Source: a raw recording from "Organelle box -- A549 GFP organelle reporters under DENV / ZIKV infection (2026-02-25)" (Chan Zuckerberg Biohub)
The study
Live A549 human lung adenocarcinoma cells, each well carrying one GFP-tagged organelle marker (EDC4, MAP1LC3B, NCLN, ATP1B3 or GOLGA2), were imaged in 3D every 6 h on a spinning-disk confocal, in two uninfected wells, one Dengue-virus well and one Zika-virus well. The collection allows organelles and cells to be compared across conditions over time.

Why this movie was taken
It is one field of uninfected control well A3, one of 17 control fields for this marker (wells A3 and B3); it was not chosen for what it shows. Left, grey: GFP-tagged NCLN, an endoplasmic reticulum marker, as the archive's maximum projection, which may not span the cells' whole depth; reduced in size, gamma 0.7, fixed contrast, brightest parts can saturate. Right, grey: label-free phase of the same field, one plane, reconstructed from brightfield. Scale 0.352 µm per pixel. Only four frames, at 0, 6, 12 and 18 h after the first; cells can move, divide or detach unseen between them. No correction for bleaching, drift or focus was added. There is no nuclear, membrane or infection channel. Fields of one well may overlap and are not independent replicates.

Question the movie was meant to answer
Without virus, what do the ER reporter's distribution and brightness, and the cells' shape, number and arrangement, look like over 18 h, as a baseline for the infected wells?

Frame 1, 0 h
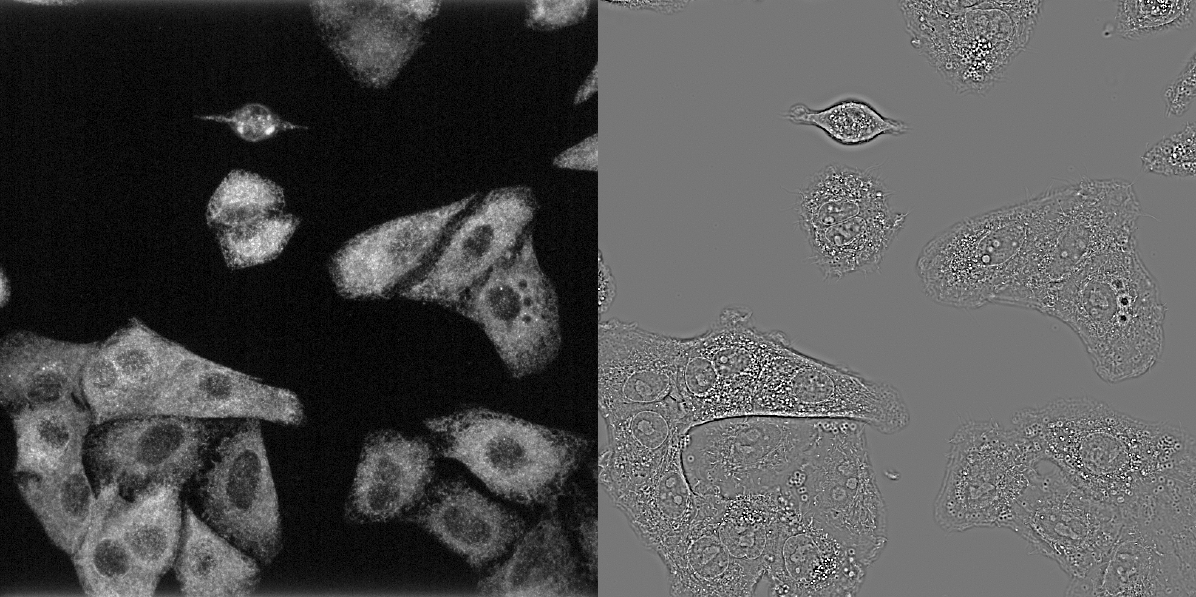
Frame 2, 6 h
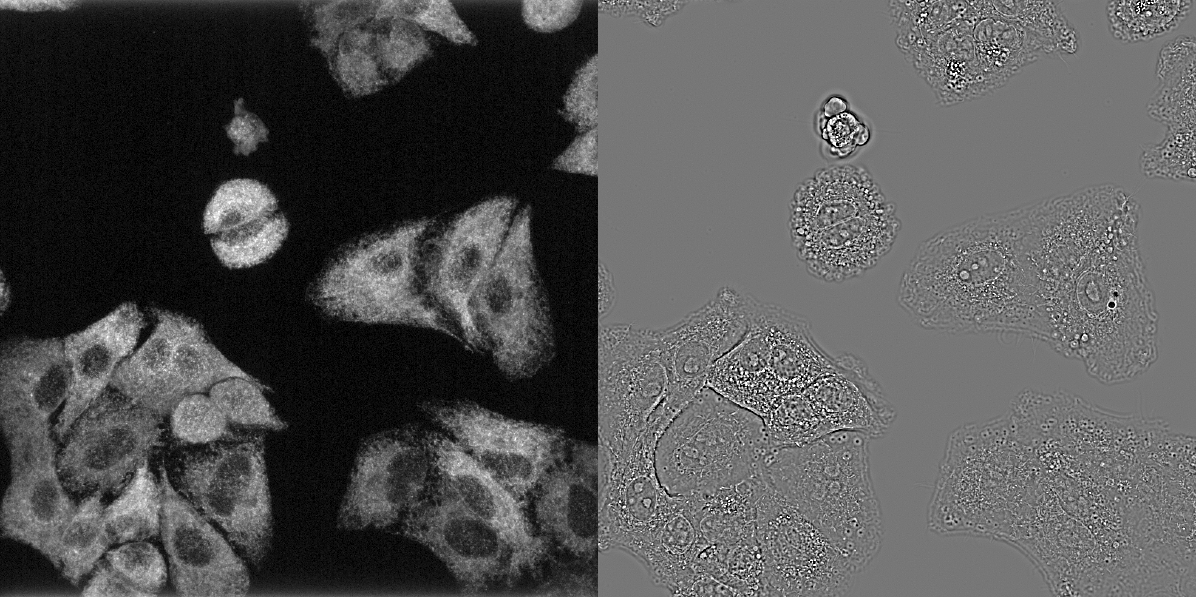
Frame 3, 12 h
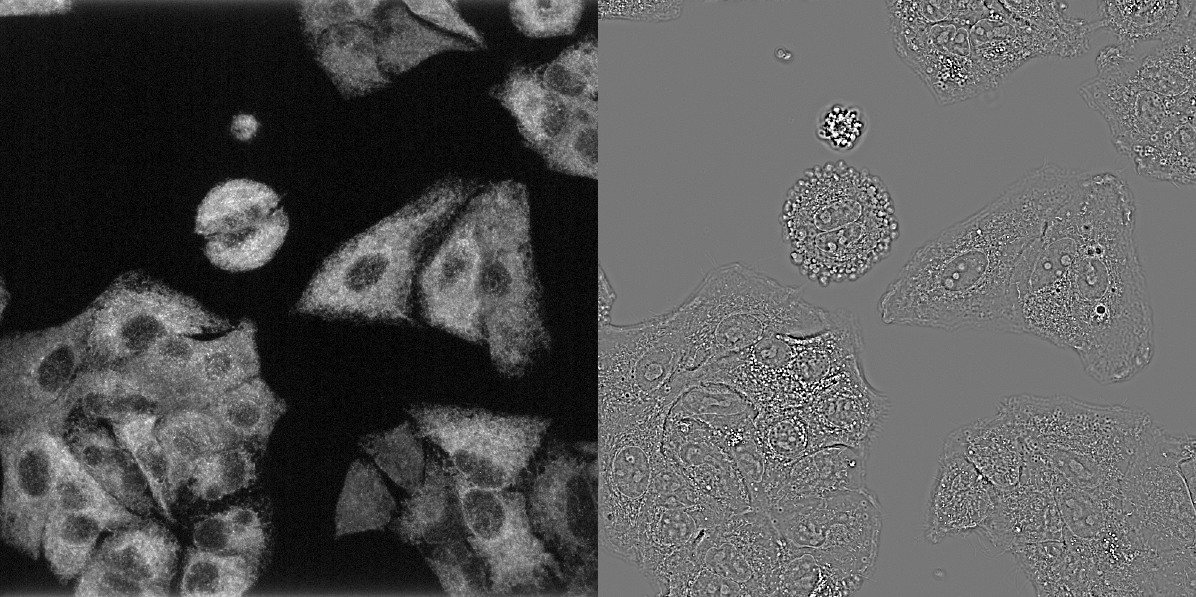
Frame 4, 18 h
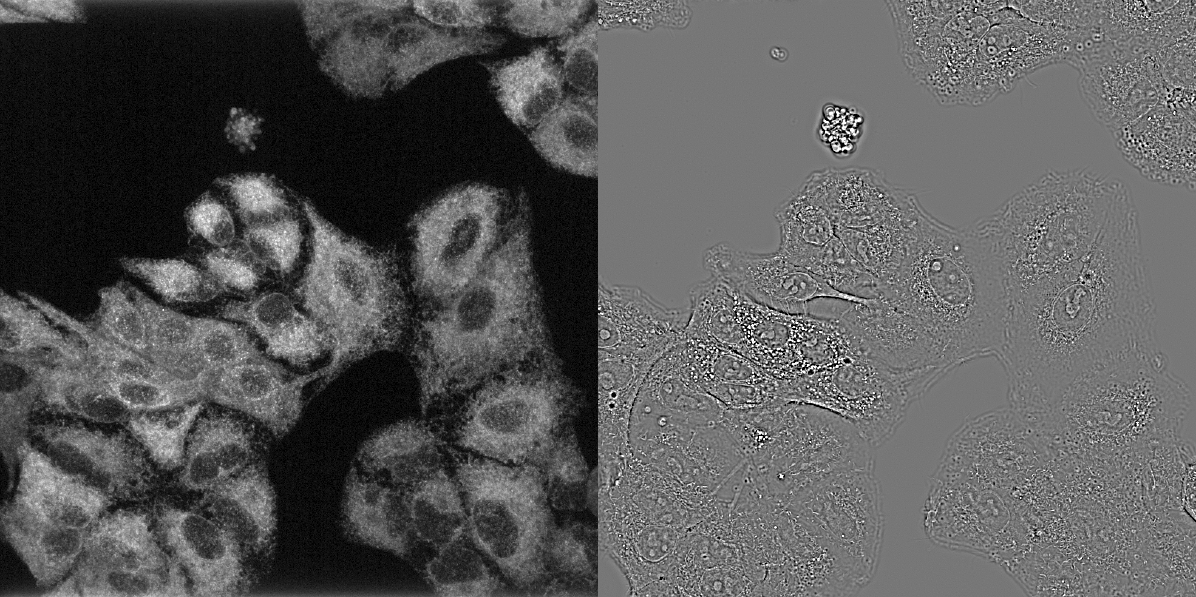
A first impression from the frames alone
A persistent two-nucleus unit is replaced by four compact cells between 12 and 18 h. Seen: for at least 12 h, two interphase nuclei and two ER masses share one rounded outline divided by a straight dark cleft. At 18 h four small cells, each with a nucleus, occupy about the same area, with a similar total NCLN signal according to the notes. Inference: either two sister cells kept contact and divided within the same 6 h, or a binucleate cell divided into several cells at once. The second route would be unusual and bears on ploidy in this cancer line. A third possibility is that some of the cells moved up from the lower-left island, which reached this site in the same interval.

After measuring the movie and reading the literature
Touching cell pair most likely became four cells
In one uninfected lung-cancer culture, a round unit with two nuclei stayed put for 12 hours and was replaced by a cluster of small cells by 18 h, most likely because two tightly joined cells each divided once in the ordinary way, although no division was seen.

What is untested comes first. No frame lies between 12 and 18 h, and there is no membrane, DNA or z-stack data here. Neither the division nor the separateness of the two bodies is seen, and everything about lineage is inference from one unit in one field.

The unit itself is real. At 0, 6 and 12 h two nuclei with nucleoli lie against a straight line inside one rounded outline, with an ER mass on each outer side. It moves about 3.5 µm in 12 h, and its summed NCLN signal grows 19%. Drift, saturation and repeated frames do not explain it.

The sequel is less simple than 'four cells'. At 18 h five similarly bright compact cells and a sixth, dimmer one lie at or near the site. Four (A-D) carry 1.04-1.21 times the pair's signal, depending on threshold; their area ratio is 1.08-1.62. The other two (E, F) carry 0.93-0.96 of the signal of the large cell that headed the nearby island at 12 h and has left its place. A neighbour gives 0.98 over the same interval. The simplest bookkeeping is pair -> A-D and island cell -> E and F, but E is as bright as C and D, and projected sums change with cell height.

One binucleate cell or two cells? Cleft ER falls to background at the ends but not between the nuclei, and the central ratio rises from 0.29 to 0.37. A pair in uninfected2_2 that is visibly two cells later has 0.34 at first and 0.21 at 18 h. The main pair is thus compatible with two cells, but without a measured binucleate cell the test does not discriminate. Nuclear areas do not settle it either.

Of five other movies, all contain a cleft pair. One pair becomes three and probably four in separate steps, three stay two, and one cannot be followed. The stepwise case favours separate cells that divide at their own time; the three unchanged pairs show that the outcome is not the rule within 18 h.

My reading: two attached cells, probably sisters, each divided once (about 80%); some of A-D came from the island (about 12%); one binucleate cell divided several ways (about 6%).

There is no source paper. Nearest in print, sisters in a colon cancer line are strongly correlated and stay close; similar sister cycle lengths are reported across many cell types, and A549 controls double in about 19 h. Multipolar division of binucleate cells is also in print. This is ordinary growth. The archive's z-stacks and predicted membrane channel could test the cleft.

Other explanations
1. One binucleate cell divided once into four (or three). About 6%. For: single rounded phase outline; ER above background in mid-cleft. Against: ER-free notches at the cleft ends; cleft ratio like that of a pair later seen as two cells; stepwise increase in the uninfected2_3 pair. Not excluded here, as no frame falls in the interval. Binucleate cells can divide in bipolar or multipolar ways (PMC5355243, opened).
2. Some or all of A-D came from the island, with or without division of only one pair member. About 12%. For: the island reached the site; its top cell left its place; E is as bright as the others. Against: the granular island group stays below the cluster; the top cell's signal is matched by E+F, though that match rests on one hand-drawn outline.
3. The pair crawled off or died and was replaced. About 2%. No matching pair or second dying body nearby at 18 h.
4. Drift, focus, saturation or repeated frame. Under 1%.

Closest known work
Nearest: PMC6299096 (opened at passages): colon cancer line; strongly correlated sisters (rho about 0.73, 80 pairs; division times as I read the passage); sisters on average 23 µm apart. Same: neighbouring sisters with similar timing. Differs: cell line, nuclear tracking, no ER or cleft pair. Left as new: only one example in an ER-tagged A549 line, which adds no principle.
PMC7018508 (opened at passages): says similar sister cycle lengths are found across many cell types. Differs: no pair morphology.
PMC6039982 (opened at passages): A549 tracking; control doubling time 19 h; sister subtrees look alike. Differs: toxin-treated lineages.
PMC5355243 (opened at passages): tracked binucleated HBEC and MeT5A cells with bipolar and multipolar divisions; covers rival 1. Differs: asbestos-treated.
PMC11287020 (opened at passages): binucleated cancer cells take bipolar or multipolar mitosis; searching it for A549 returned no passage.
PMC3208627 (not opened; abstract opening): tetraploid cells and multipolar mitosis.

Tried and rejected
Cleft profile as proof of two cells: rejected. Control pairs give central ratios of 0.18-0.43 and the main pair 0.29-0.37, so it fits, but no undoubted binucleate cell was measured. Nuclear area as a ploidy test: rejected, weak outlines and one plane. Whole-frame registration as drift: rejected, moving cells dominate. Assigning E to the pair: disfavoured but not excluded; it needs 33-53% more signal in 6 h and leaves 43-45% of the island cell's signal unaccounted for. However, the uninfected2_3 pair's signal rose 2371 -> 2782 -> 3002 -> 3446, steps of 8-17%, which shows sums do not stay constant. Comparison by infection: not made, one field per virus and both pairs cut by the edge.

